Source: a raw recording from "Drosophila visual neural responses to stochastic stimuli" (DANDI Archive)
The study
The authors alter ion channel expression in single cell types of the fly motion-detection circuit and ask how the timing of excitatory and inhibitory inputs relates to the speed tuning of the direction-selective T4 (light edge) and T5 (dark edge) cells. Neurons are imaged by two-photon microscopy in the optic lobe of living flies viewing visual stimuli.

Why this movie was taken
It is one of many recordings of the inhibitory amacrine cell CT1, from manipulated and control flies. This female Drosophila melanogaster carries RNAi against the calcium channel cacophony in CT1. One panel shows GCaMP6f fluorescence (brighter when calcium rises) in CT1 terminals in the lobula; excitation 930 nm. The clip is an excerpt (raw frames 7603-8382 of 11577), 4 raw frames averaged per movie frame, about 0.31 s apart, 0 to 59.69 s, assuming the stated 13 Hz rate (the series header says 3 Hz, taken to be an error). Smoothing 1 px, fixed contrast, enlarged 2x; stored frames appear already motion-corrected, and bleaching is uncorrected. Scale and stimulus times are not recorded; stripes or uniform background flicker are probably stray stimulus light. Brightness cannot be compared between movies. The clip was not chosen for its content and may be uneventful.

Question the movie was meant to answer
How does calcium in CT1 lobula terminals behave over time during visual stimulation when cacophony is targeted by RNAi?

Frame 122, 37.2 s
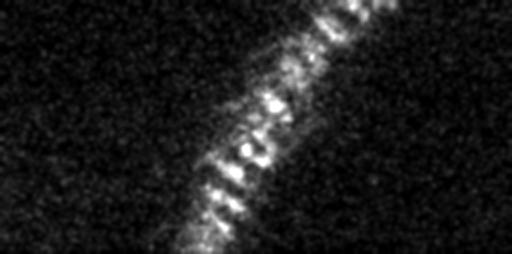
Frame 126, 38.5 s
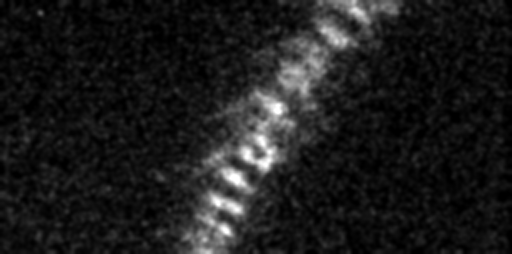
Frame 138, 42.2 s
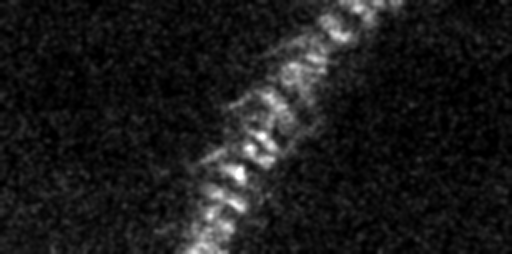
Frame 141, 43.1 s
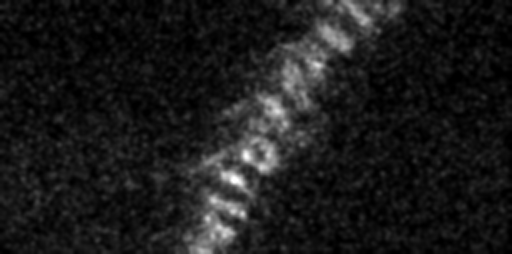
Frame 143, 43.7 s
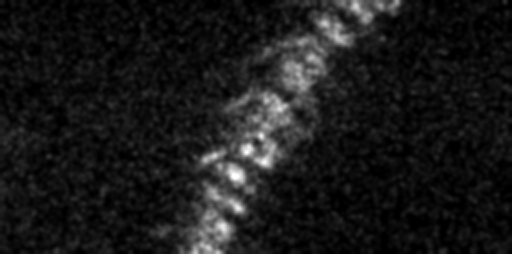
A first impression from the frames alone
Largest shared calcium rise starts between the flicker periods. Seen in frames: the whole band climbs from about 35.1 s, steepest at 36.0-36.3 s, to a peak at 37.2 s nearly 40% above its low point, then stays raised for several seconds. Background flicker, the only hint of stimulus timing, had stopped at about 34 s and returned only at about 39 s. Established knowledge: CT1 terminals are thought to be electrically well isolated, with Tm9 as their main lobula input. Inference: a common drive outside the possible stimulus reached every column. Candidates are a behavioural or neuromodulatory state, a rebound after a stimulus ends, or a stimulus without stray light. The other flicker offsets, at about 14, 24 and 54 s, show no comparable later rise, which weighs against a simple rebound. Movement at the onset may inflate the size.

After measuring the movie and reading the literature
Shared terminal brightening accompanies a brain jolt
Once in a one-minute clip from one fly, all ten measured stretches of a visual inhibitory neuron's terminals brightened together by about a third for several seconds, starting as the brain shifted and between the apparent stimulus periods; the cause is untested.

The deciding tests could not be run: there is no stimulus log, behaviour record or calcium-insensitive channel. What follows is one clear event in one fly. 

CT1 is a single inhibitory neuron with a terminal in each column, and its terminals are reported to act independently (review). A brightening they all share therefore suggests common drive, or an artefact. 

The brightening is there. The band climbs from 35.1 s, jumps at 36.3 s, peaks at 37.2 s at 46% above its low, and stays high until about 40 s. Ten of ten segments rise, by 24-38%. It begins in a gap between flicker periods; none of the five other gaps shows it. The rise at 51.4 s is of similar fractional size. 

The brain was displaced at its onset. Left-edge margins from motion correction appear at 35.7-36.3 s, at 51.4-52.0 s and weakly at 12.6 s, beside the three highest peaks. A search-corrected shift test gives p = 0.006, but on two onsets. Against this, no other motion measure shows such coupling, four other large displacements lack a comparable rise, and brightening starts about a frame before the large margin. The other two margin-linked rises fall inside flicker windows that, with 29-34 s, have raised signal, so they may be visual. 

Focus is the main artefact to fear. The pattern is distorted at onset, so the onset size is unsafe. On the plateau, pattern and contrast match baseline; gated frames still show +32%, and 14 of 14 position-matched frames are brighter than any match (+24% on average). The pattern measure falls with brightness in 822 and 616, so it can detect focus loss. A pattern-preserving axial shift stays possible. Projection is not involved, and neither averaging nor rigid shifting would create seconds of brightening. The excerpt cannot give a rate. 

My best account is a real shared calcium rise accompanying movement or arousal (about 45%). An unlogged visual or other sensory event (about 30%) and a focal change (about 20%) remain. Cause, direction and any role of cacophony are untested. None of five other movies repeats it, and in 616 none of the three largest steps coincides with large displacement. 

The source paper could not be opened; the record is silent. The nearest paper I opened shows walking raising activity brain-wide, GABAergic neurons included. What would be new is only the identified cell, CT1; ten keyword searches found no such report. The full recording with its stimulus and behaviour logs would decide.

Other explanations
1. A visual stimulus without stray light, or another unlogged sensory event, to which the movement may be a reaction: about 30%. FOR: no log; three flicker windows show raised signal (194, 191, 202 against 169, 169, 173 in their preceding gaps). AGAINST: 0 of 5 other gaps shows such a rise. 
2. Focal (axial) change: about 20%. FOR: displacement and distorted pattern at onset; no second channel; 822 and 616 show brightness following pattern match. AGAINST: recovered pattern and contrast, all segments up, position-matched frames dimmer in 14 of 14, motion regressors explain 9% of variance. A pattern-preserving axial shift is not excluded, and the onset size is unsafe. 
3. Rebound after a stimulus: under 5%; 0 of 4 other offsets shows it. 
4. Gain, laser or bleaching change: under 2%; background stays at 34-37 through the rise.

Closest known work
Nearest: PMC10168698 (opened, passages): spontaneous walking raises activity across the fly brain, including GABAergic neurons, with optic-lobe components mapped, and a similar global pattern with eyes covered. Same: shared movement-linked rise including inhibitory neurons. Left as new: only the possible case in identified CT1 lobula terminals; here behaviour was not recorded. 
PMC8371135 (opened, passages): CT1 has local OFF and negative ON fields; an octopamine agonist sharpens Tm9, CT1's main input, and lowers its OFF responses. No shared CT1 rise in passages read, and the Tm9 effect does not readily predict a rise. 
PMC10213501 (review, opened, passages): each CT1 neurite acts independently; locomotion and octopamine modulate other visual neurons. 
PMC3810598 (not opened, abstract only): octopamine enhances responses of a fly motion-sensitive neuron.

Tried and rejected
In-plane shift as sole cause: rise survives re-registration and position matching. Stray light: background flat. Saturation: negligible. Rebound: 0 of 4. A general rule that displacement raises signal: rejected; lag correlations for any-direction displacement are at most 0.22 here and at most about 0.2 (mostly near zero or negative) in four other movies. Left-margin coupling elsewhere: r = 0.10 in 616, -0.33 in 822. First registration script failed and was rerun. 
Processing: the stored motion correction created the black margins, but a rigid shift cannot raise brightness for seconds across the whole band. Four-frame averaging and 1 px smoothing blur events below 0.3 s, so the order of movement and brightening is unresolved. The excerpt (780 of 11577 raw frames) hides how often such rises occur. Fixed display contrast was inverted to raw units and cannot produce the rise.

